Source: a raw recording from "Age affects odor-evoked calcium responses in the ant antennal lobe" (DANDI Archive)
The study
The authors image the antennal lobe of living clonal raider ants (Ooceraea biroi) during odour stimulation, comparing workers about two weeks old (nurse-like) with workers about two months old (forager-like). The odours are five general odorants and two alarm pheromones, at 3% or 48% in paraffin oil, plus paraffin oil alone.

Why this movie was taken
It is one of many recordings in the collection, not chosen for what it shows, and may be uneventful. A 15-day-old worker was given 3% 4-methyl-3-heptanone, an alarm pheromone, triggered from 2.4 to 7.4 s. GCaMP6s in Orco-positive olfactory sensory neurons reports calcium in their axons in the glomeruli. Two-photon, right antennal lobe; up is lateral, right is anterior, though the picture may be rotated or mirrored. Top row: mean of 4 planes 25-70 µm deep; bottom row: mean of 4 planes 85-130 µm deep. Left: fluorescence. Right: dF/F against the first 3 volumes (dark grey none, brighter a rise, black a fall). 40 volumes, 1.21 s apart, 0 to 47.18 s; 0.385 µm per pixel. Only 8 of 33 planes are used, so some glomeruli are missed. Planes are aligned in x and y only: depth shifts can cause flicker or lobe-wide mottling, and bleaching slow dimming.

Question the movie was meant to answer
Does calcium in the antennal lobe change around the pheromone stimulus in this young ant, and if so where, when and for how long?

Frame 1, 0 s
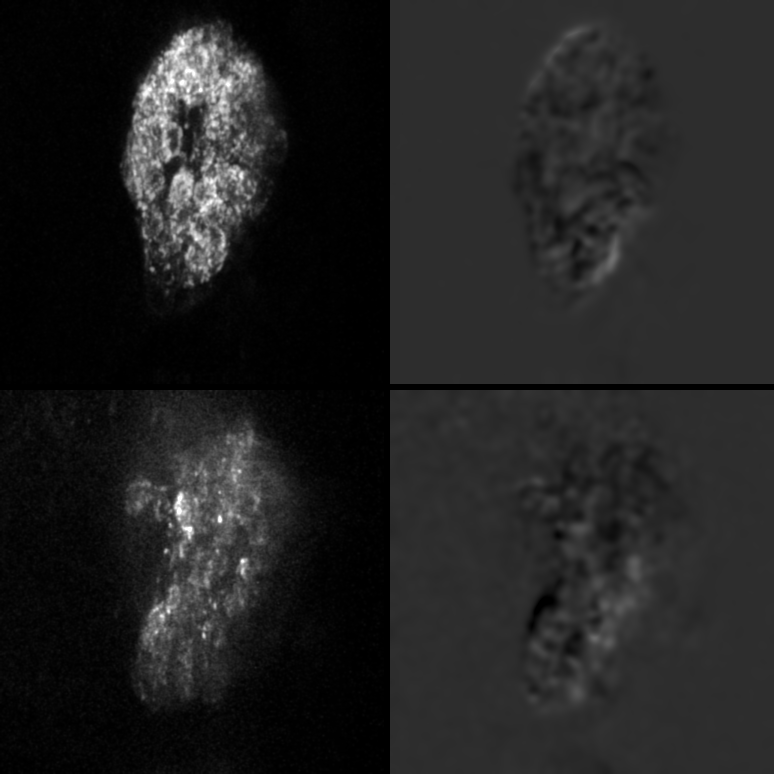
The antennal lobe is the ant's first odour-processing centre, and what glows here is its sensory input: axons of Orco-positive olfactory neurons, whose cell bodies sit in the antenna. From work in this and other insects, neurons sharing an odorant receptor generally converge on the same glomerulus, where they synapse onto projection neurons and local interneurons. When odour opens receptor–Orco channels, the neurons spike, calcium enters their terminals and GCaMP6s brightens, so each odour becomes a pattern of active glomeruli. In clonal raider ants, alarm pheromones have been found to activate only a few of about 500 glomeruli. This trial asks whether 4-methyl-3-heptanone does so in a young worker.

The lobe is now in its pre-odour state. Resting GCaMP6s fluorescence already outlines packed, rounded glomeruli in the shallower planes, around a dark core probably made of unlabelled neurites, glia or tracheae. The deeper axons look dimmer and more punctate, at least partly because light scatters. No whole glomerulus stands out in dF/F. The thin bright rims on the shallow lobe and the dark crescent along one deep edge follow tissue borders, so they more likely reflect slight movement than calcium. Ongoing spontaneous firing cannot be judged from this one volume.

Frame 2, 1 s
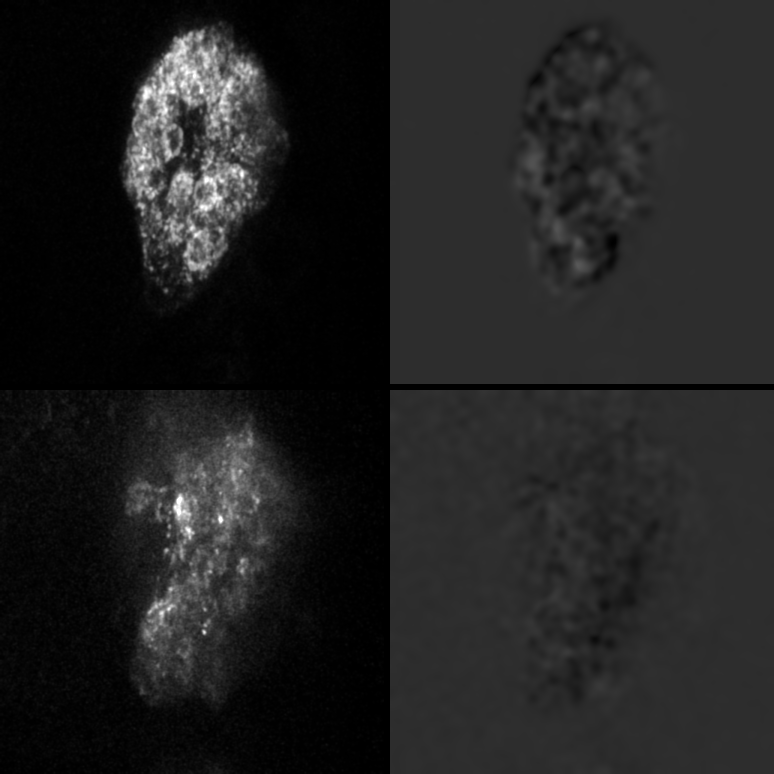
The sensory axons are still in their pre-odour state, with no sustained, glomerulus-wide calcium rise. The shallow lobe's edge that was brighter than baseline is now darker, while the deep crescent has vanished and the deep planes are nearly flat. Calcium entering terminals should fill a glomerulus and decay over a second or more, not flip sign along a border, so this strengthens the movement reading. Both volumes also belong to the three-volume baseline, so a high value in one forces low values in the others.

The shallow glomeruli now show clearer ring-like outlines, including one beside the dark core, probably because a small depth shift cuts them differently. Such rings would fit sensory terminals concentrated in the glomerular shell, as in honeybees, with unlabelled projection-neuron and interneuron branches in the middle. Any pheromone response must exceed this roughly one-volume flicker and persist.

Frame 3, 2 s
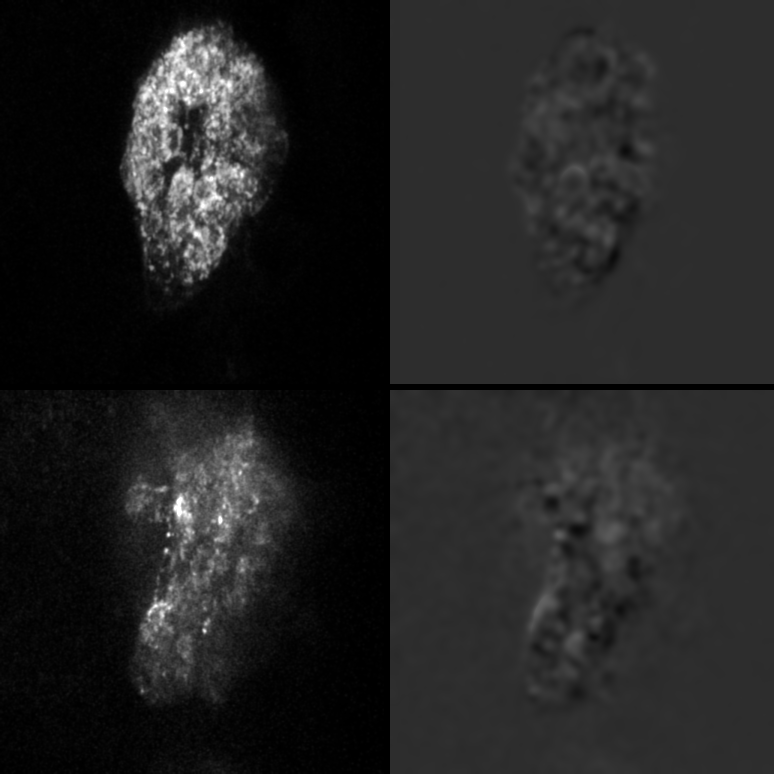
The sensory axons reach the stimulus trigger with no calcium rise that can be called a pheromone response. This volume falls at about 2.4 s, just as the odour is triggered. Vapour must still travel to the antenna, dissolve in the sensillum lymph and reach the receptors before spikes arrive here, so little or no response is expected yet.

The deep lobe is more mottled than a second ago, with a bright crescent along one border and bright patches beside dark ones. Such pairing suggests that tissue and puncta have shifted slightly, perhaps with haemolymph pumping or muscle activity. Two rounded deep patches are faintly raised and roughly glomerulus-sized, so early or spontaneous activity there is possible, but they need to persist. The shallow glomeruli show only weak mottling and less distinct rings, consistent with another small depth change.

This is also the last baseline volume, so any very early response would be partly subtracted from later dF/F.

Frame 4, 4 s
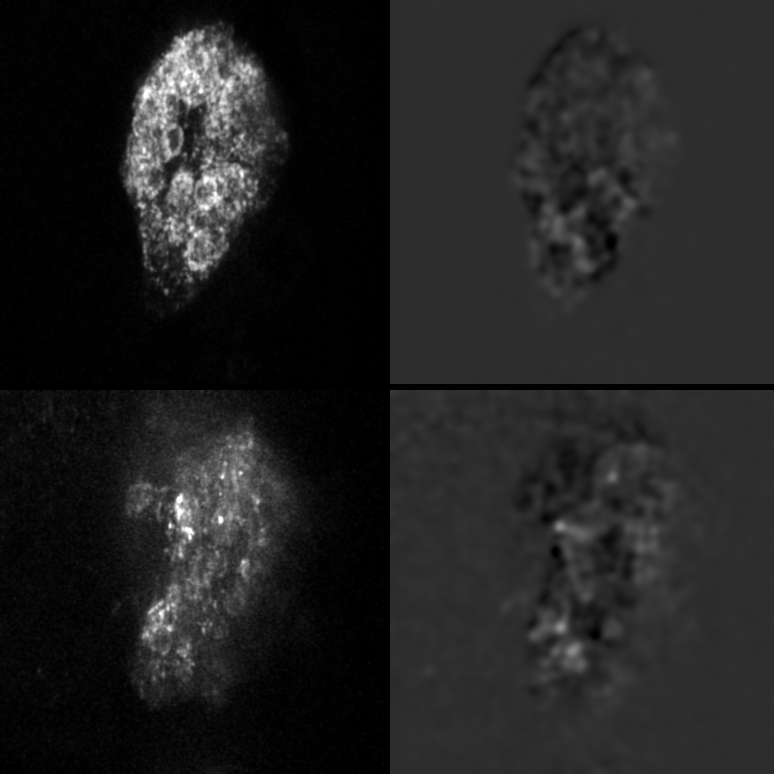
The sensory axons have now had about 1.2 s since the trigger, long enough for odour-evoked spikes to arrive, and a cluster near the nominally medial end of the deep lobe probably begins to take up calcium. Fluorescence there is about 50% above its pre-odour level, against changes of about 15% or less at the same place before the odour, and a small spot just lateral to it rises as much. The shallow lobe still closely resembles its pre-odour structure, so a large depth change of the whole lobe is unlikely.

Movement is still part of the picture. The more lateral deep lobe changes its fine structure, with a streak where bright axon puncta shifted and dark areas alongside, and this streak brightens as strongly as the cluster. Of the two rounded deep patches noted at 2 s, one has gone dark, which argues against sustained activity there; the other is overlapped by the brighter, broader cluster. Calcium entry in one or a few glomeruli is therefore the better reading for the cluster, but it needs to hold its place and outlast the flicker.

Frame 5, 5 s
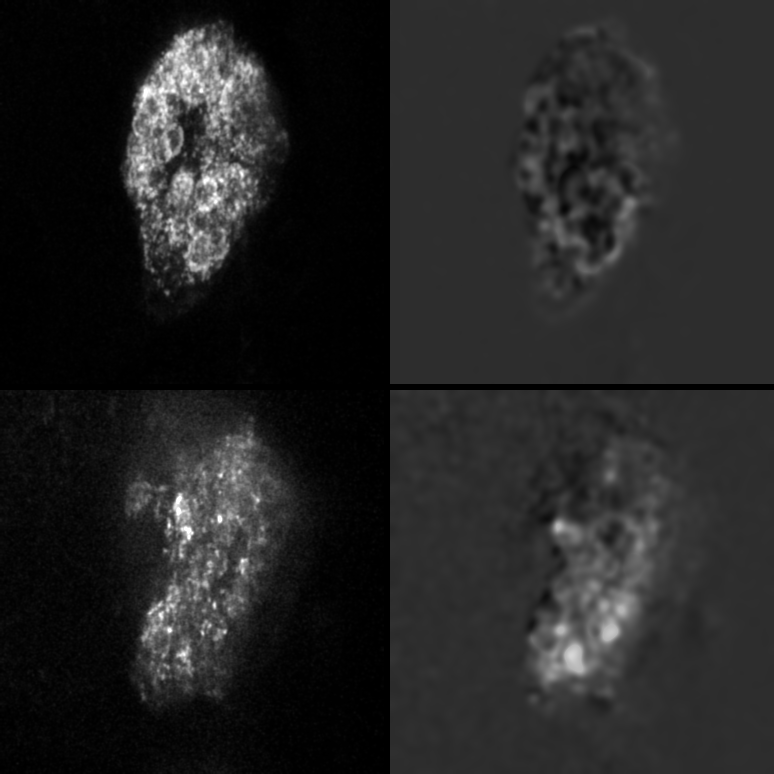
The sensory axons now show the first convincing sign of pheromone-evoked calcium entry, about 2.4 s after the trigger with the odour still on. Near the nominally medial end of the deep lobe, two compact, roughly glomerulus-sized patches have become the brightest in dF/F. One grows from the candidate cluster at 4 s and the other from a faint round spot beside it, and the fluorescence there looks brighter too. Because they fill in and strengthen in place, above the earlier flicker, spiking neurons of one or two receptor types are a better explanation than movement alone. This supports calcium entry at the 4 s candidate.

A weaker rise spreads over much of the medial deep lobe. It could be lower-level activity, out-of-focus light from active terminals, or a depth shift, which the bright rim and dark mesh of the shallow glomeruli suggest is also happening. No shallow glomerulus fills convincingly. Persistence will be the next test.

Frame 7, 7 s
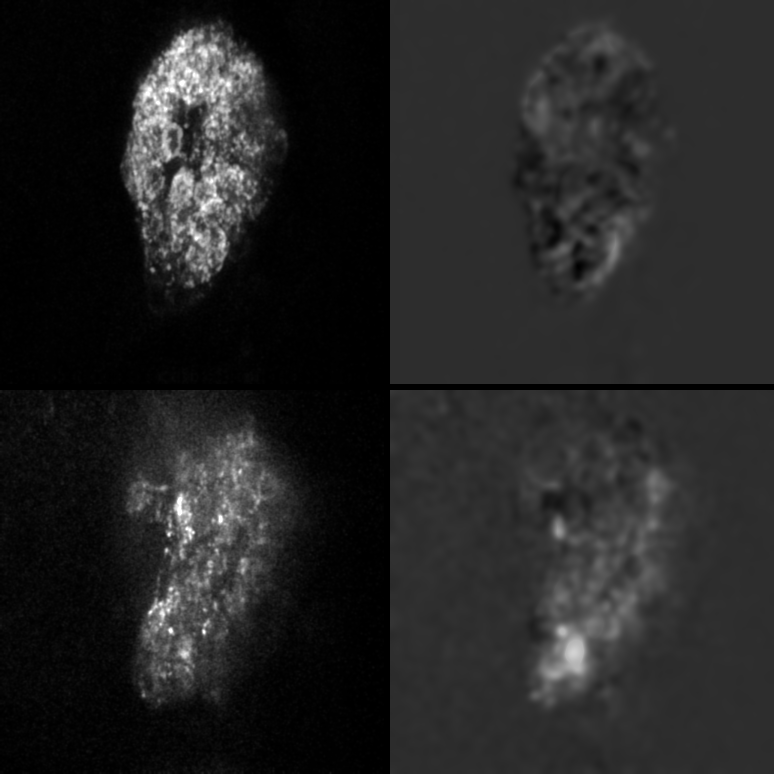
Sensory axons in one glomerulus-sized patch near the nominally medial end of the deep lobe keep their calcium high, which strengthens the case for a pheromone response. The patch has stayed in place for three volumes, about 2.4 s: its fluorescence peaks near 2.8 times the pre-odour level at 6 s and is about 2.5 times at 7 s, as expected if one receptor type keeps firing while the odour is on. A small spot beside it also persists, perhaps part of the same glomerulus or a neighbour, and a weaker curved rise lies at the medial tip.

The second patch, on its anterior side, was as bright as the first in raw fluorescence at 6 s, at about 2.7 times its pre-odour level, but has now fallen to about 1.6 times and sunk into its surroundings before the trigger ends at 7.4 s. Adaptation could contribute, but the axon puncta around it also return to their pre-odour arrangement in this volume. A depth shift therefore probably carried this glomerulus into and out of the sampled planes, which hides its time course without ruling out a response. In another trial of this pheromone in the same ant, a patch at a roughly corresponding anterior site also fills, and comes and goes between volumes, so a second responder remains likely. Shallow glomeruli still show no sustained filling.

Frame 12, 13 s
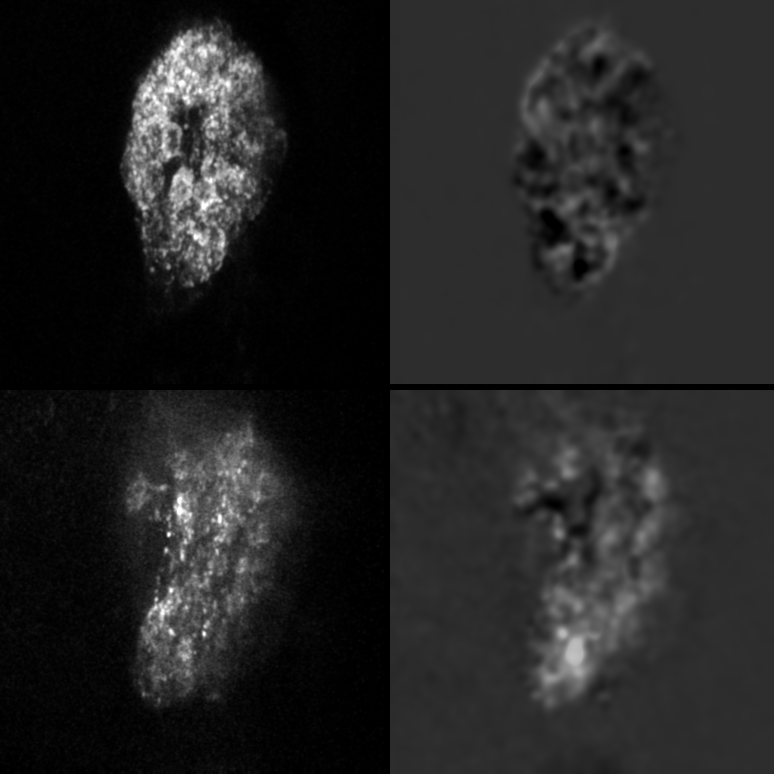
Sensory axons in the medial patch of the deep lobe keep a raised signal after the odour trigger ended at 7.4 s, but their calcium is already declining from its 6 s peak. Fluorescence falls to about 2.3 times the pre-odour level at 8 s, then levels off near twice that level from 10 to 13 s; dF/F hides much of this fall because its brightest values are compressed. The 8 s volume is a good test, because the shallow lobe was then nearly flat, suggesting tissue close to its baseline depth, yet the patch, its small neighbour and the medial tip stayed raised. Calcium leaves GCaMP6 sensors at roughly 1 to 5 per second in vitro (PMC5138832), too fast to explain signal lasting six seconds past the trigger, so the neurons probably kept firing more weakly, perhaps because pheromone lingered on the antenna or in the airflow.

From about 10 s the shallow mottling deepens and a dark branching region grows in the lateral deep lobe, while the broad deep rise returns. These suggest a depth shift that could now be propping up part of the patch's signal; its surroundings are themselves about 1.5 times their pre-odour level. The second, anterior patch regains only a rise like that of its surroundings, so this interval neither confirms nor excludes it as a responder.

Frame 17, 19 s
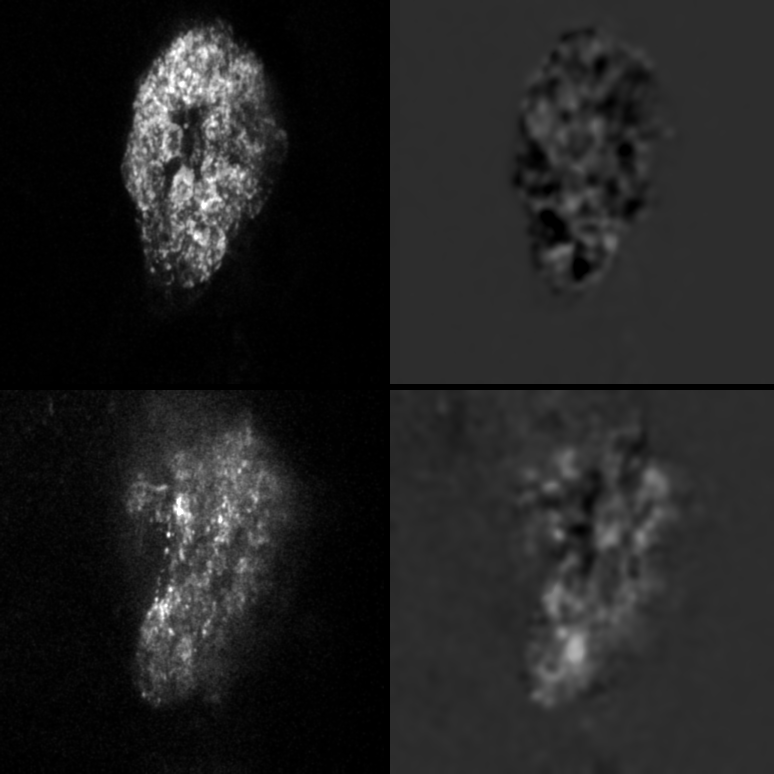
The sensory axons in the medial deep patch are probably losing calcium slowly, up to twelve seconds after the odour trigger ended. Fluorescence in the patch slides from about twice its pre-odour level at 13 s to about 1.9 times at 16 s and about 1.6 to 1.7 times at 18 to 19 s, still in place and above its surroundings; its small neighbour fades too. Firing that weakens as pheromone leaves the antenna, or as the neurons adapt, would explain so gradual a fall. GCaMP6s unbinding is too quick to account for the whole delay.

The shallow mottling and the dark branching region of the lateral deep lobe persist while the patch dims, and the fine structure of the medial deep lobe hardly changes from 13 to 19 s. The lobe therefore stays at one shifted depth, so the fall is unlikely to be movement, although an offset from that shift may raise the whole area. The broad deep rise falls over the same volumes, but by less than the patch. No shallow glomerulus fills.

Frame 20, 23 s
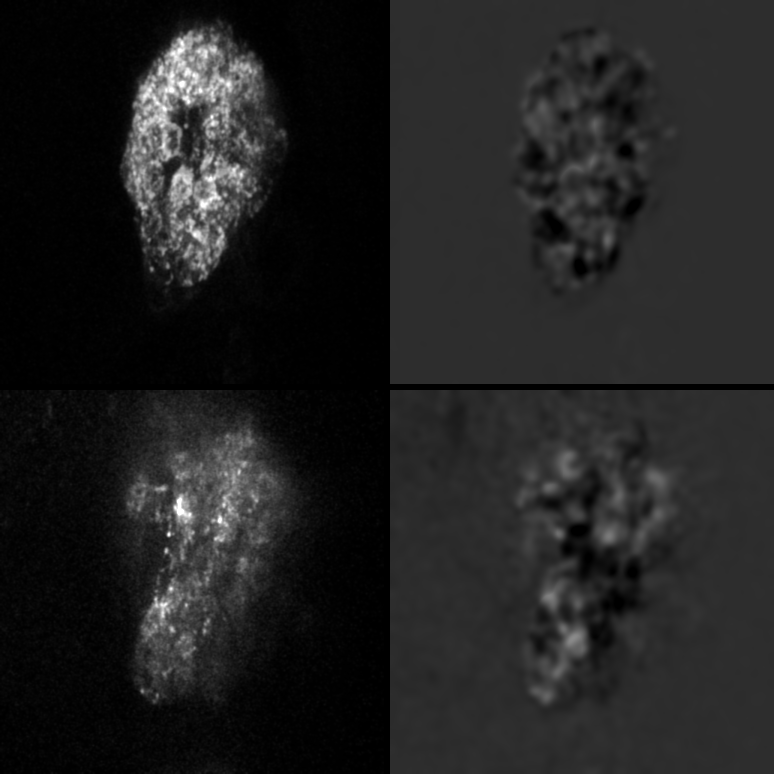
The deep lobe most likely shifts in depth again between 21 and 22 s, so the medial patch's second dimming cannot be read simply as its axons losing calcium. The patch is only slightly below its 19 s level at 21 s, about 1.6 times its pre-odour fluorescence, then falls to about 1.4 and 1.2 times at 22 and 23 s as the broad deep rise collapses and a dark mesh opens along the anterior side of the lobe. The fine structure of the medial end changes abruptly at the same step. Inhibition of sensory terminals by local interneurons could lower calcium widely, but such an abrupt, patchy fall below baseline with a change in structure fits tissue movement better. Shallow mottling also rearranges modestly by 23 s.

A raised patch nonetheless remains at 23 s, almost 16 s after the trigger ended, but its brightest part now lies a few micrometres more lateral, probably because the planes cut the glomerulus differently or catch part of a neighbour. Some calcium from slow pheromone clearance may persist there. The medial tip is also still raised, and scattered lateral deep spots are now similarly bright, so the residue is weaker evidence than the earlier peak.

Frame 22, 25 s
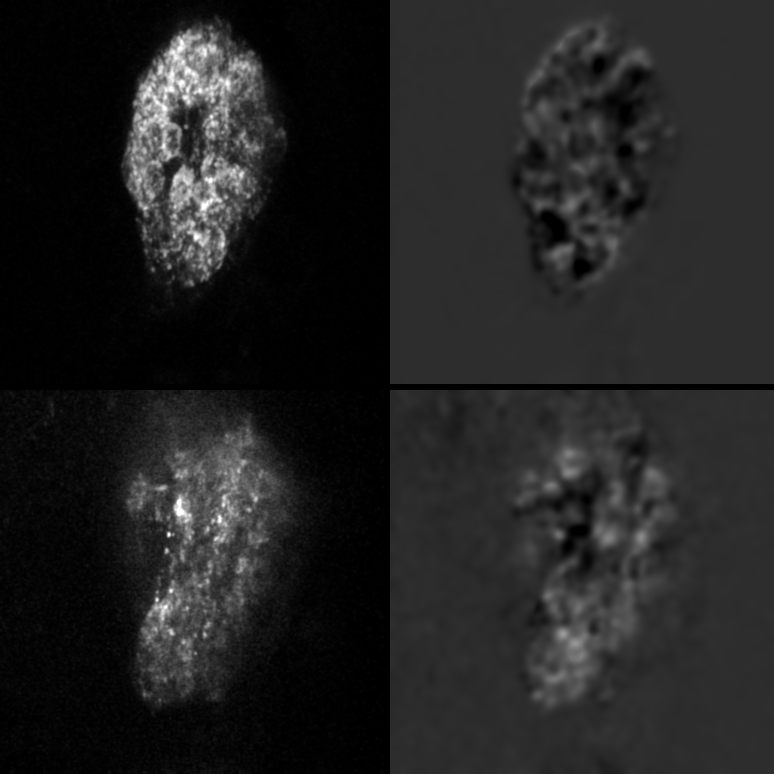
The deep lobe probably shifts back toward its pre-22 s depth between 24 and 25 s, rather than its sensory axons firing anew. The pattern barely changes to 24 s; then, within one volume, the dark mesh on the anterior side largely fills in, a diffuse rise covers the whole medial end, and the fine structure there returns to almost exactly that seen at 21 s. The shallow lobe gains a bright rim along its lateral border at the same moment, as expected if the brain moves as a whole. A late burst across many receptor types could also brighten medial glomeruli, but would not readily explain that rim or the restored structure.

This reversal supports the movement reading of the fall at 22 s. It also allows the medial patch to be compared at a matched depth: its centre has fallen from about 1.6 times the pre-odour level at 21 s to about 1.3 times, no more than the tissue around it. The axons in this glomerulus have therefore probably lost nearly all of their pheromone-evoked calcium by about 18 s after the trigger ended, although a small remnant cannot be excluded.

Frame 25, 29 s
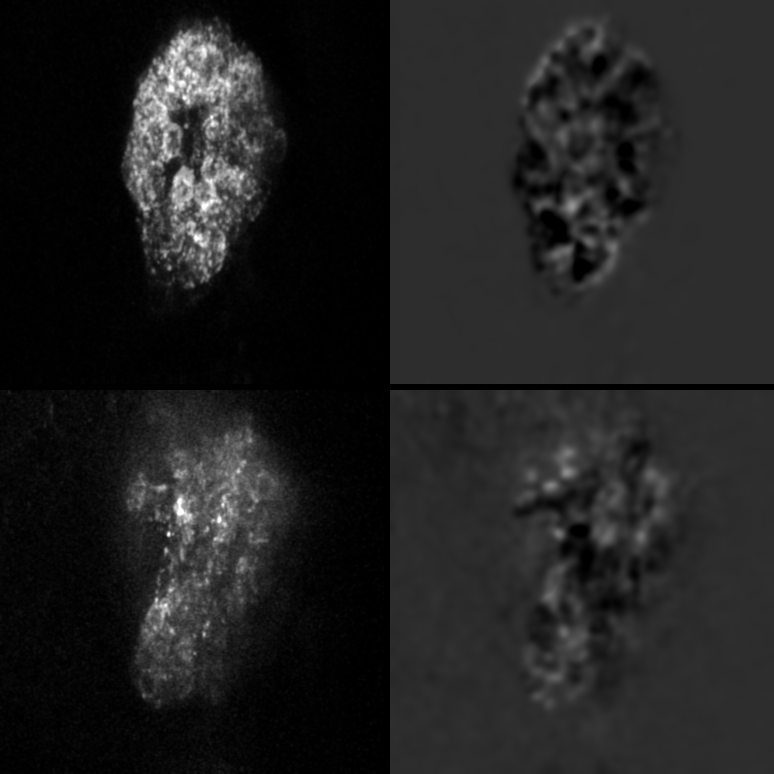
The deep lobe probably slips in depth again between 28 and 29 s, much as it did at 22 s, so this second collapse is unlikely to report sensory axons losing calcium. The diffuse medial rise weakens a little to 28 s, while a dark sliver opens along the posterior border; then, within one volume, dark mesh reopens across the anterior side and the medial end turns patchy. Its rounded outlines also look different in raw fluorescence, as if the planes now cut other glomeruli or other levels of them. A similar fall, recovery and fall within about 8 s suggests the tissue moves between two positions, perhaps driven by muscle or haemolymph pressure.

The medial patch remains only faintly raised, no more than scattered spots elsewhere. Any pheromone-evoked calcium in its terminals, about 22 s after the trigger ended, can no longer be separated from movement. The shallow glomeruli keep their fixed mottling, with none filling.

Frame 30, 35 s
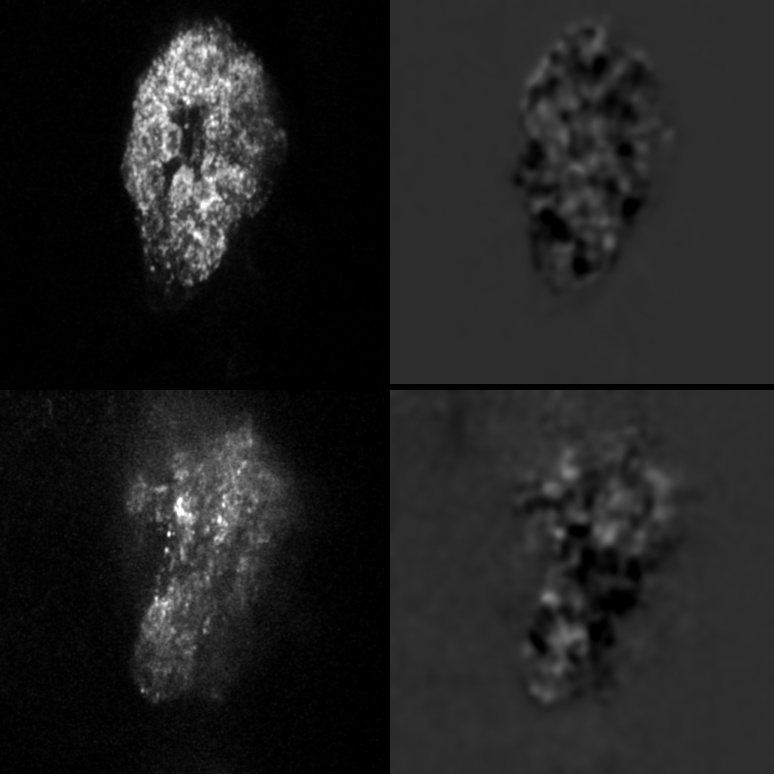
The deep lobe probably settles at a shifted depth, and its sensory axons show no new calcium event that can be told from movement. After the slip at 29 s, the dark mesh on the anterior side deepens within one volume and then stays almost unchanged to 35 s. The fine structure of the medial end closely resembles that seen at 22 to 24 s, so the tissue seems to have returned to the same second position and this time does not swing back. Sustained inhibition of these terminals remains possible, but it would not readily produce such a sharp mesh with bright spots alongside.

The terminals at the centre of the medial patch are now at or below their pre-odour signal. The faint bright spot left nearby lies several micrometres more lateral, next to the patch's small former neighbour, and at 35 s it sharpens together with a dark hollow beside it. This pairing points to a slight shift rather than renewed firing about 28 s after the trigger ended. The shallow mottling softens around 31 to 33 s and partly returns, with no glomerulus filling.

